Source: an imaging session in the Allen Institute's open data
# The mouse quits, and the interneurons of its visual cortex carry on

Twenty-eight minutes into an hour of spotting picture changes for water, this mouse stopped working. She had caught 74 of 91 changes, while spoiling another 243 trials by licking too early. Then she broke into a sprint, and caught 2 of the next 175. She was not asleep: her average running speed rose from 17 to 27 cm/s. The pictures kept coming, so the same inhibitory neurons of primary visual cortex saw the same task twice, once when it mattered to the animal and once when it apparently did not.

Little changed for them. They still marked each new picture, about a quarter less strongly, and the half of them that ramp up when a picture is overdue ramped just as high. The large swings in their activity came from elsewhere: from whether anything was on the screen, and from whether the mouse was running. Even the pause to drink a reward, an event that excites some interneurons in other experiments, left four cells in five quieter.

## The circuit and the experiment

Cortical inhibition comes from several families of neurons. Parvalbumin cells restrain the cell bodies of excitatory neurons, and somatostatin cells restrain their dendrites. VIP cells, common in the upper layers, mainly inhibit somatostatin cells and are inhibited by them in return. Layer 1 has its own inhibitory types, which sit among the axons arriving from distant areas.

In this adult female mouse, all these families could make the calcium indicator jGCaMP8s. A two-photon microscope followed eight planes, 26 to 314 µm deep, about eleven times a second. The account rests on 419 cells with stable, usable signals, leaving out those evidently seen twice in neighbouring planes. Their molecular identities are unknown here, so every family name attached to them below is an inference. Activity is given in points, one point being a fluorescence change of 1% of baseline (% ΔF/F in the figures). The average cell sat at about 13 points during the task.

The mouse was already trained, and the eight photographs were the protocol's familiar set. One picture flashed for a quarter of a second every three quarters of a second, with grey in between. A lick just after it changed earned water. About one flash in 25 was omitted. Five minutes of grey screen came before and after the task, and a 30-second film, shown ten times, closed the session. Pupil and eye measurements were not available.

## Ignored changes still reach the interneurons

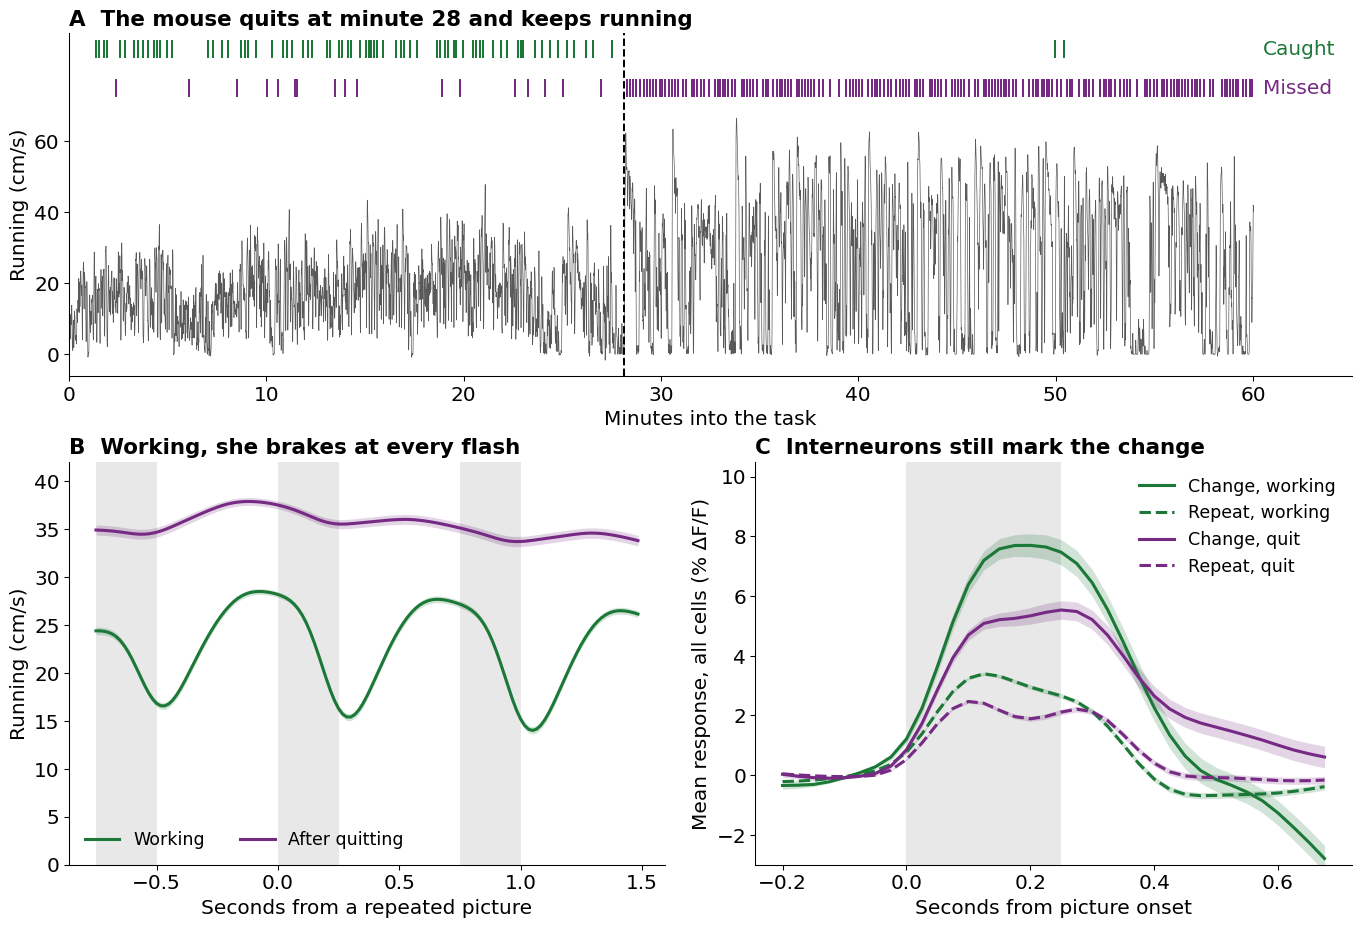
*Grey bars mark pictures. Bands show standard errors. Panel B shows periods of running only.*

While she worked, the mouse ran in time with the screen. Even on repeats that drew no lick, she braked from about 28 to 16 cm/s, was slowest 0.3 seconds after picture onset, and sped up again before the next flash. She seemed to prepare a stop for each picture and then call it off. After she quit, the dip shrank from 12 to 2 cm/s. It was just as diminished when the two halves were compared at equal speeds.

The interneurons kept reporting what she now ignored. A changed picture raised the average cell by 6.8 points while she worked, against 2.9 for a repeat. Afterwards the figures were 4.9 and 2.1. Both responses lost about a quarter, and a change remained a little over twice as effective as a repeat. Some of that loss may be gradual adaptation, since responses were already falling before she quit.

The population's response to a single flash identified which of the eight pictures it was 70% of the time before quitting and 73% after, on held-out trials. It separated changes from repeats somewhat less well afterwards, scoring 0.89 instead of 0.96 on a scale where 0.5 is chance. Her legs also showed that the news got through: she slowed by 6.5 cm/s at an ignored change and by only 1.7 at the repeat before it.

Even while she worked, the 17 changes she missed evoked as much activity as those she caught (7.1 and 6.5 points), so the average response did not reveal whether she would lick. The extra response to a change probably arises because a new picture uses inputs that repetition has not yet worn down. Why she quit is unknown, though she had drunk about half a millilitre by then.

## Half the cells climb through the gaps, whether or not the mouse is working

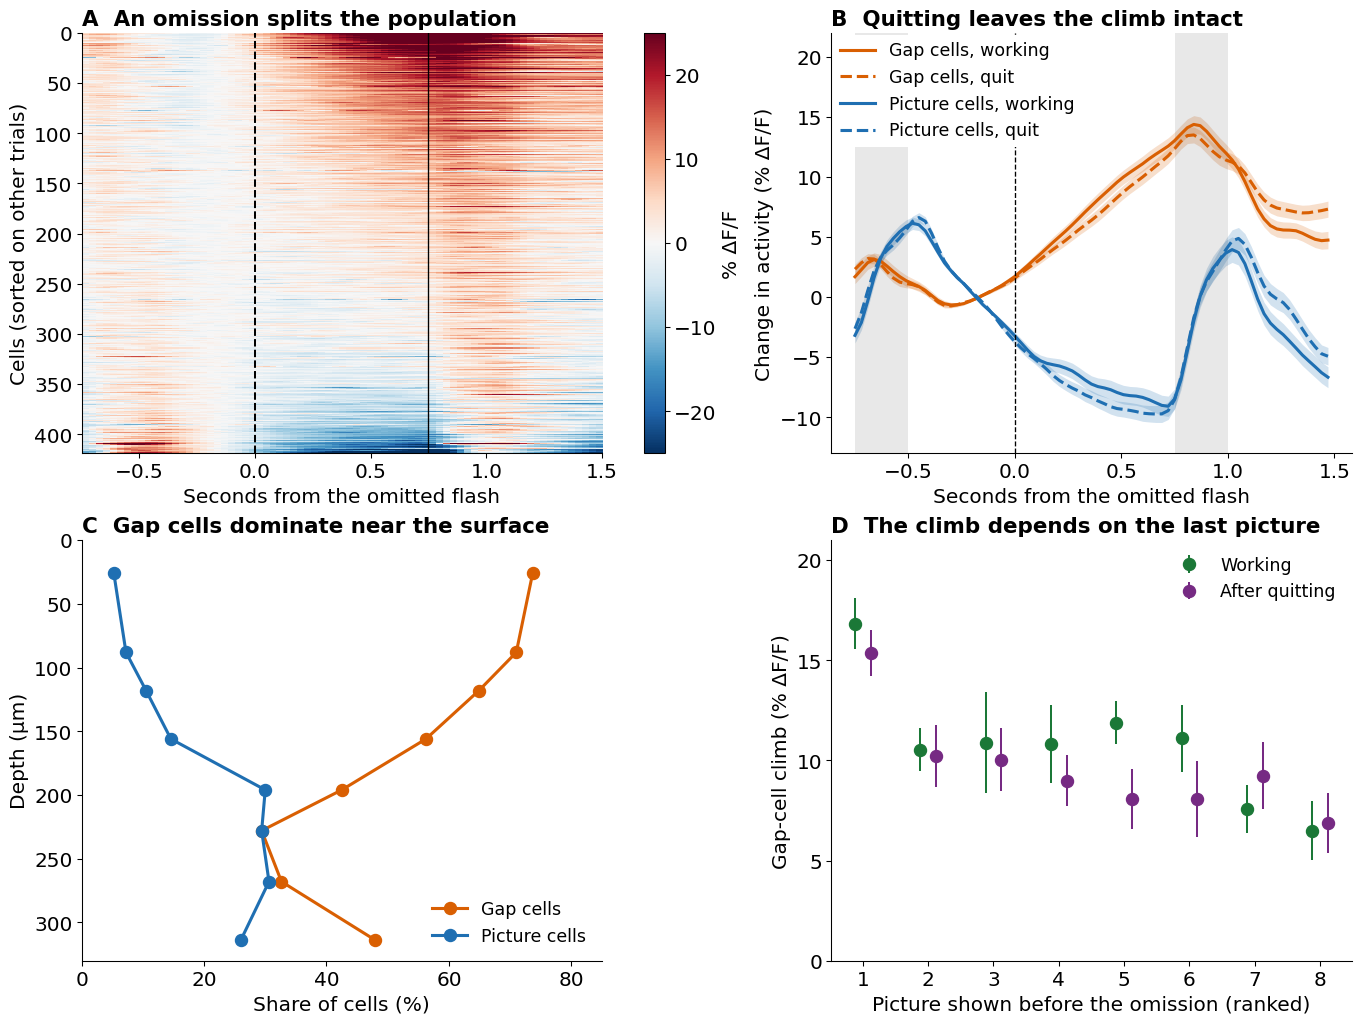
*The dashed vertical line marks when the omitted picture was due.*

An omitted flash pulled the population apart. Activity climbed in 218 cells (52%), here called gap cells. It sank in 80 (19%), here called picture cells because they were driven by the flashes and faded without them. The remaining 121 did neither reliably. These are the two ends of a continuum, and the continuum runs with depth. Gap cells made up 74% of the layer 1 cells at 26 µm, under a third at 228 µm and 48% in the deepest plane. Picture cells rose from 5% at the surface to about 30% from 196 µm down.

The climb began about 0.3 seconds before the next picture was due, so it started in every ordinary gap. Normally the next picture cut it short, about a tenth of a second after appearing. When none came, the climb steepened modestly and went on, with no burst at the expected moment. The group rose on 97% of 179 omissions. The rise was about three and a half times larger in the cell bodies than in the tissue around them, so it was not background glow.

Quitting made no measurable difference. The climb was 10.7 points before and 9.7 after, or 10.3 and 10.4 when the mouse was running in both cases. Each cell kept its own amplitude (correlation between halves, 0.93). Standing still did matter, cutting the climb to 5.8 points, although only 11 omissions found her motionless.

Her behaviour, in contrast, was transformed. While working, she licked wrongly at 59% of the pictures that followed an omission, compared with 12% of ordinary repeats. After quitting she did so at 3%. The size of the climb did not foretell those errors.

Such ramps are known in VIP cells of mice viewing familiar pictures (Garrett et al., 2020, eLife). Electrical recordings in visual cortex show ramps that pass uninterrupted through an omission and persist during passive viewing (Nitzan and Buzsáki, 2025, Science Advances). Here the ramp survives the animal's own decision to stop, and it occupies so much of the superficial population that it probably extends beyond VIP cells. A plausible mechanism is release from inhibition. Each picture drives the picture cells, perhaps somatostatin and parvalbumin cells, which would hold the gap cells down until that drive fades. VIP and somatostatin cells are known to prefer weak and strong stimuli respectively (Millman et al., 2020, eLife).

## Both groups carry a trace of the picture that has gone

The climb averaged 16 points after one particular photograph and 7 after another, from nearly the same starting level, and the same two were the extremes in both halves of the session. The first was the real exception, as the other seven did not differ reliably. It was also the photograph that kept picture cells at their lowest level, as release from inhibition would predict.

Most gap cells (91%) also settled at a standing level that depended on the picture being repeated. Their levels during the grey between flashes identified it about 81% of the time, where chance is 12.5%, even when the code was learned in one half of the session and tested in the other. At the end of an omission, more than a second after the picture had vanished, they still gave 63%. This was special neither to gap cells nor to the gaps. Their levels during the flash did about as well, and picture cells and the remaining cells each scored about 90% in the grey.

Calcium lingers and sums across repeats, and with its slow decay discounted the gap cells' score in the grey fell to 47%. So these figures do not prove that firing itself holds a memory. Lingering calcium is a poor explanation, however, for a rise that differs between pictures from the same starting level. One guess is that each photograph leaves its own pattern of adaptation, or its own local step in brightness when grey returns.

## Drinking quiets the inhibitory network, much as any halt does

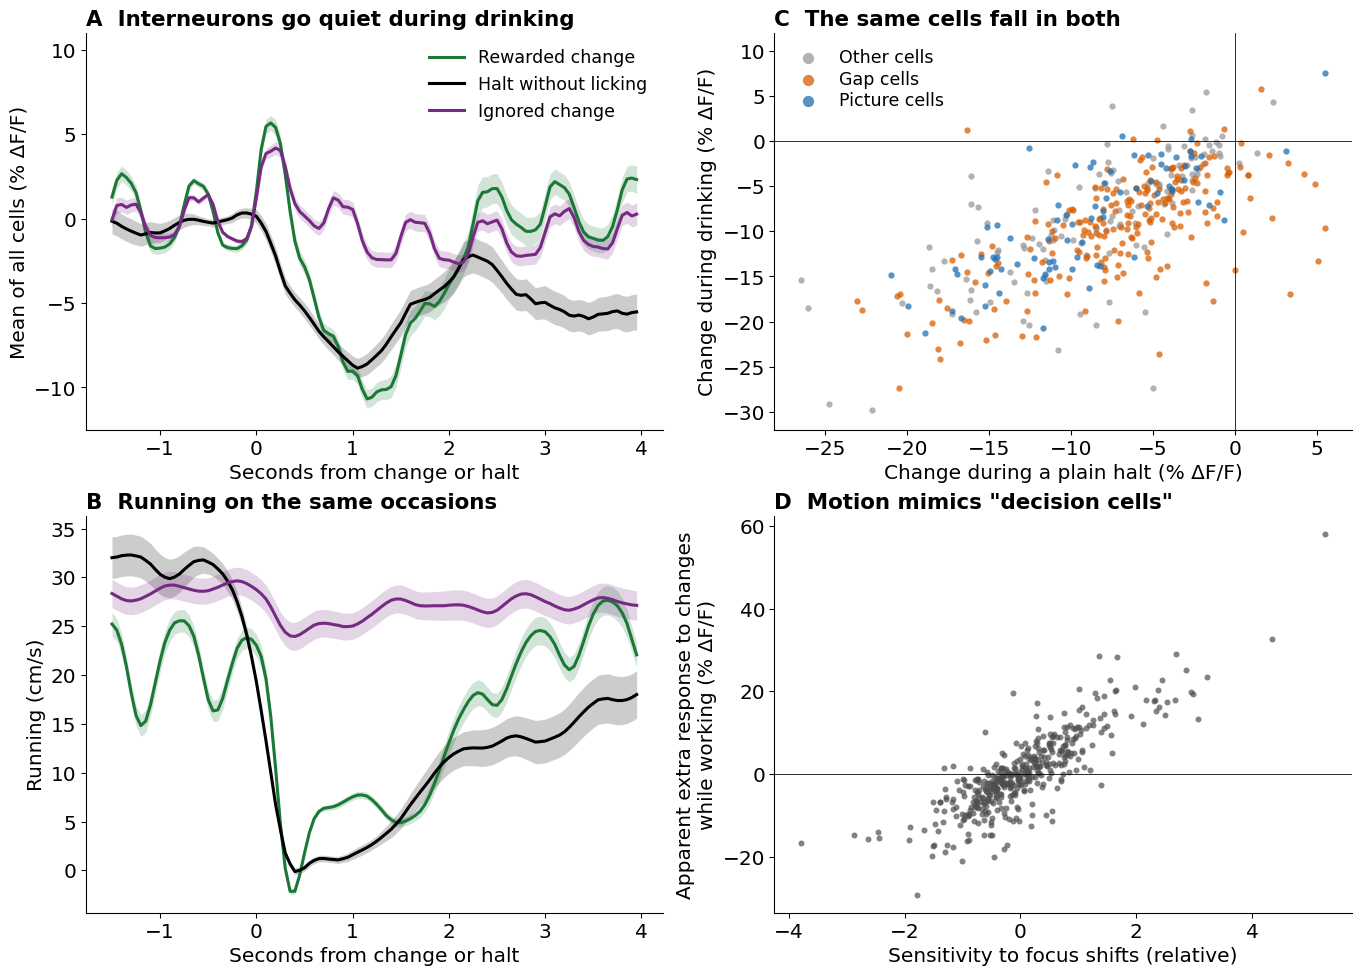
After a caught change, the brief visual response gave way to a collapse. Of the 419 cells, 343 (82%) fell below their earlier level and only 4 rose. The average went from 13.5 points to 2.8 at 1.15 seconds after the change, and had recovered by 2.3 seconds. Gap cells and picture cells, opponents during an omission, fell equally. The fall appeared at every depth, and 277 cells still showed it with the surrounding glow fully subtracted. Ignored changes produced almost none.

This contrasts with a well-known result. During early learning of an auditory task, reward excites most VIP cells across the cortex, including visual cortex (Szadai et al., 2022, eLife). Here only 5 of the 218 gap cells were raised in the half second after the water arrived.

One likely reason is that the mouse stopped running to drink. About 80% of the cells followed running speed, with the population lagging by roughly 0.2 seconds. On 62 occasions after quitting she halted without licking or reward. Activity then fell by 7.8 points, compared with 9.1 over the same interval of drinking, and largely in the same cells (correlation 0.68). Long unrewarded bouts of licking lowered it by about 4 points.

Speed is not the whole account, because the running disc kept turning at about 7 cm/s while she drank. The relation between speed and activity seen after quitting predicts at most about a third of the drinking dip. Either those slow turns were postural shuffles that the cortex treats as standing still, or drinking adds a suppression of its own.

Running is known to raise activity in all three major interneuron families during visual stimulation (Pakan et al., 2016, eLife). Here, allowing for the fading of the previous response, it enlarged the picture cells' response to a flash by nearly half at 0.1 seconds and doubled it by 0.3 seconds. Stopping would withdraw such support, and a fully expected reward may add too little to offset the loss.

One tempting result was largely false. Sixty cells seemed to respond to changes at least 10 points more strongly while the mouse worked, as decision cells might, and 49 did the reverse. But her hard braking evidently shifted the brain through the plane of focus. A cell's apparent preference was predicted by its sensitivity to such shifts, inferred from rapid jitter in its signal (correlation 0.84; panel D), and matched how it brightened or dimmed as the focus drifted over the hour. Movement accounted for about 70% of the variation among cells. The other numbers here are partly corrected for it, and because it brightens some cells and dims others, it barely touches the population averages.

## A slow tilt in depth accompanies the quitting

One thing did shift near the moment the mouse gave up. Between the eight minutes before and the eight minutes after, at matched running speeds and away from licks, the standing level of gap cells fell from 17 to 13 points. That of picture cells rose from 11 to 15. This was the largest such shift of the hour, but it followed depth more than cell group. In the upper four planes, gap cells fell by about 6 points and unclassified cells by 3.5. In the lower four, every group rose by 2 to 3 points, gap cells included.

A drop in neuromodulatory drive to the upper layers could do this, lowering the floor on which the ramps stand while sparing the ramps themselves. But this is a single event, and the focus was drifting in opposite directions in the top and bottom planes, so part of it may be optical. Nor is it a gauge of motivation. Gap cells regained their level without the mouse resuming work, and averaged about 14 points in both halves of the task.

## The end of the task acts like one long omission

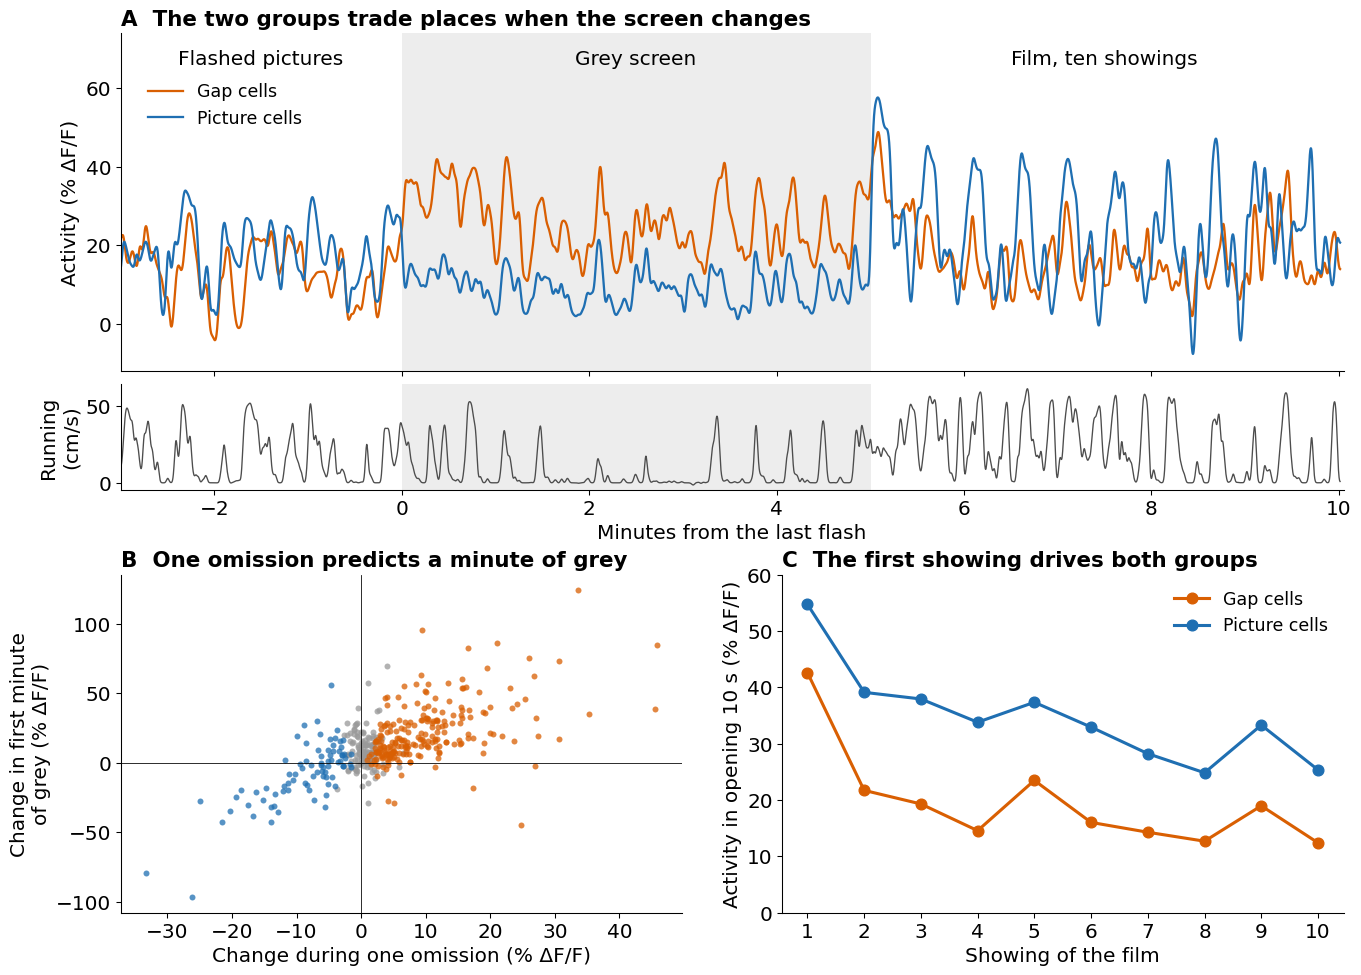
When the flashes stopped for good, gap cells climbed for about three seconds and then stayed high. Over the first minute of grey they stood 22 points above the preceding minute, and 94% of them had risen. Picture cells fell by about 7 points. Running speed was nearly the same in the two minutes (15 and 13 cm/s). In the fifth minute of grey, gap cells were still 13 points up.

A cell's response to one missing flash predicted its response to that first minute of grey (rank correlation 0.61). The start of the task had shown the mirror image: picture cells gained 22 points, gap cells lost 6, and the correlation was −0.59. It is hard to believe that the mouse expected a flash for five minutes after a task she had abandoned half an hour earlier. More simply, a blank screen lets these cells be active and the flashing pictures hold them down. The omission ramp would then be the first second of their return to that state.

## The film's first showing finds both groups active at once

The strongest activity of the whole session came with no reward at stake. In the opening ten seconds of the film, the average cell reached 48 points. The most active ten seconds of the task had reached 32. The same footage gave only 29 points on its second showing, although the mouse was running faster (34 against 20 cm/s). For 76% of cells, the first of the ten showings was the strongest.

Picture cells leapt from 10 to 55 points. Gap cells, already at 34 with the mouse running in front of a grey screen, might have been expected to drop. Instead they edged up to 43, though only three in five rose and part of the rise was shared with the surrounding glow. On later showings the usual opposition returned, with gap cells averaging 16 points during the film against 26 over the whole grey period.

So gap cells are not always quiet when picture cells are active. VIP cells are known to be driven by novel pictures and suppressed by familiar ones (Garrett et al., 2020), and a similar switch may have played out here within a minute. Startle, or recovery from adaptation during five blank minutes, would fit too. Whether this mouse had seen the film before is not known from this session.

## A few cells go their own way

The two largest omission ramps both belonged to layer 1 cells. Each reached 46 points, more than four times the gap-cell average. They were exceptions even there, since the typical layer 1 gap cell climbed about 10 points.

About five cells clearly preferred rest to running, in the grey periods, both halves of the task and the film. Three lay in the deepest plane and one in layer 1. That last cell was the oddest of all. On the grey screen it opposed running strongly (correlation about −0.63, both before and after the task). It was a gap cell, dipping by about 6 points after each flash, yet over several seconds it drifted to a level set by the picture being repeated, from 16 points for one photograph to 55 for another. Its preferences were nearly identical before and after the mouse quit (correlation 0.92). Some molecular subtypes, including certain neurogliaform cells and putative layer 1 VIP cells, are known to favour rest (Bugeon et al., 2022, Nature), and this cell could be one of them.

## What the session suggests

In this one mouse, the inhibitory network of upper visual cortex moved in two main ways. Pictures tipped activity from mostly superficial gap cells towards mostly deeper picture cells, and a blank screen tipped it back. Running lifted both groups together, and stopping let both fall. Working for water showed most clearly in the pauses to drink, where halting and reward could not be separated. The connections behind these patterns, and their effect on the excitatory neurons, were not observed. What was observed is that signals resembling expectation and change detection ran on for half an hour after the animal had stopped licking for changes.

